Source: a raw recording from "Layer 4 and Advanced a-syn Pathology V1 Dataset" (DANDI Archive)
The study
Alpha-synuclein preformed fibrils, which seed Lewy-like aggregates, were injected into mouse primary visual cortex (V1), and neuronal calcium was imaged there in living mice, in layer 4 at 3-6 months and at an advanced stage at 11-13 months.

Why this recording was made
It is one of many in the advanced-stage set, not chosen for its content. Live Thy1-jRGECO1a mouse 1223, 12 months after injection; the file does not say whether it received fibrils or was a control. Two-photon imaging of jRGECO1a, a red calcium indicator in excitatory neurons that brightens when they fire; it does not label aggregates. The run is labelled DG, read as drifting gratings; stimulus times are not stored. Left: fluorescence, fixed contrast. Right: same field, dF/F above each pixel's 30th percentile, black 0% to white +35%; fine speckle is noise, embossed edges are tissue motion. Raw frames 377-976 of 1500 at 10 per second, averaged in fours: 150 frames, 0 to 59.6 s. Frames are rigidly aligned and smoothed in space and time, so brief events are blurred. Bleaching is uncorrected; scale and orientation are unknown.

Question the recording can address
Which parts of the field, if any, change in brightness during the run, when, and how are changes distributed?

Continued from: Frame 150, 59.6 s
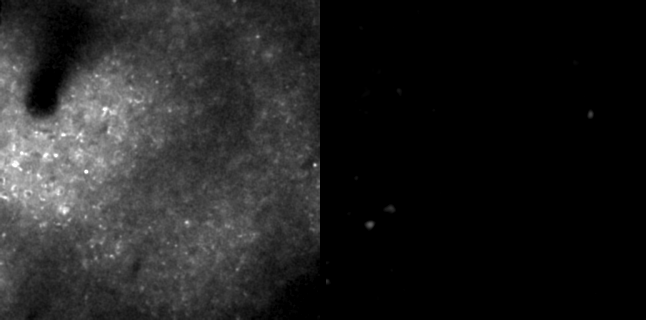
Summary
Excitatory V1 neurons admit calcium when they fire and then pump it out, so jRGECO1a glows briefly during each burst. Throughout the movie, small, changing sets of cells fired and mostly returned to background within about one to two seconds, close to the limit set by smoothing. Single sources at 0-2 s gave way to a scattered group at 2.8-3.2 s, followed by rounds at 5.6-7.2 s and 9.6-11.2 s and overlapping bursts in the patch (12.8-15.2 s). Another widespread group appeared at 16.8 s and was mostly silent by 18.0 s. Later rounds had different leaders, including a ring-shaped patch neuron at 24.4-25.2 s, the lower field at 28.4 s, a cell at the vessel's tip at 28.8-31.2 and 40.0 s, a distant cell at 41.6-42.0 s and lower-edge cells at 58.8-59.2 s. The diffuse signal sometimes rose with these groups, probably through shared neuropil input, but strong firing at 24.8, 29.6 and 55.2-56.4 s occurred when it was low. Field-wide dips at 36.0 and 59.6 s left fine structure sharp and fit a fall in neuropil calcium; those at 31.6, 50.0-51.2 and, in part, 55.6-56.0 s dimmed it too, as focus or light loss would. None establishes silence.

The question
The movie answers this partly. It clearly shows compact, soma-sized sources brightening intermittently, scattered inside and outside the bright patch, with staggered onsets and decays. The best evidence is at 2.8, 12.8-14.8, 16.8, 24.8, 28.4, 36.8, 41.6-42.0 and 53.6 s, where many rises also appear in raw fluorescence. The vessel core stays dark. Broad changes are real in the recording but mixed in cause: several (2.8, 15.6, 16.8, 36.0, 59.6 s) leave fine structure unchanged and favour diffuse neuropil signal, others (43.6, 51.2 s) involve motion, focus or light loss, and a slow decline of about 8% fits bleaching. Smoothing blurs exact timing. Without stimulus times or treatment identity, the movie cannot show grating responses or an effect of fibrils.

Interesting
1. One lower-edge cell, bright at rest, is probably active repeatedly (2.4-4.8, 12.8-13.6, 34.8-35.2, 42.4, 47.2, 59.2 s); the source at 0.0 s spans it and an adjoining structure. It fires with the same ring-shaped partner at 2.8 and 35.2 s. It could be hyperexcitable, have raised resting calcium or simply hold more indicator. Repeated activity is fairly certain, the cause is not. Targeted electrical recording, calibrated calcium imaging and later phospho-synuclein staining of the same cell would help.

2. Cells return at regular intervals. The ring-shaped patch neuron fires at 24.8, 36.8 and 48.8 s, and about half of the strongest sources tend to repeat after 12 s, against about one in eight after 10 s, with smaller peaks at other multiples of 4 s. Another run of this mouse and one of mouse 1229 show the same lags; a run of mouse 1258 and an 11-month run of this mouse show them weakly. A repeating grating sequence is the simplest guess, with an internal rhythm or acquisition effect less likely. The recurrence is fairly certain, its cause is not; recorded stimulus times would settle it.

3. Neighbours take turns, as in the patch at 6.8-7.6 s and among three upper distant cells at 15.2-16.8 s. They could have different tuning or inhibit each other through interneurons. Confidence is moderate because motion can mimic swaps. Faster imaging with stimulus times, a static reference label and interneuron silencing would test this.

4. Some bright puncta persist without matching transients, clearest beside the active neuron at 15.6 s. They may be lysosomal indicator, known for jRGECO1a (PMC4846379), or lipofuscin. Persistence is clear, identity is a guess. Emission spectra, LAMP1 staining and unlabelled age-matched mice could distinguish these.

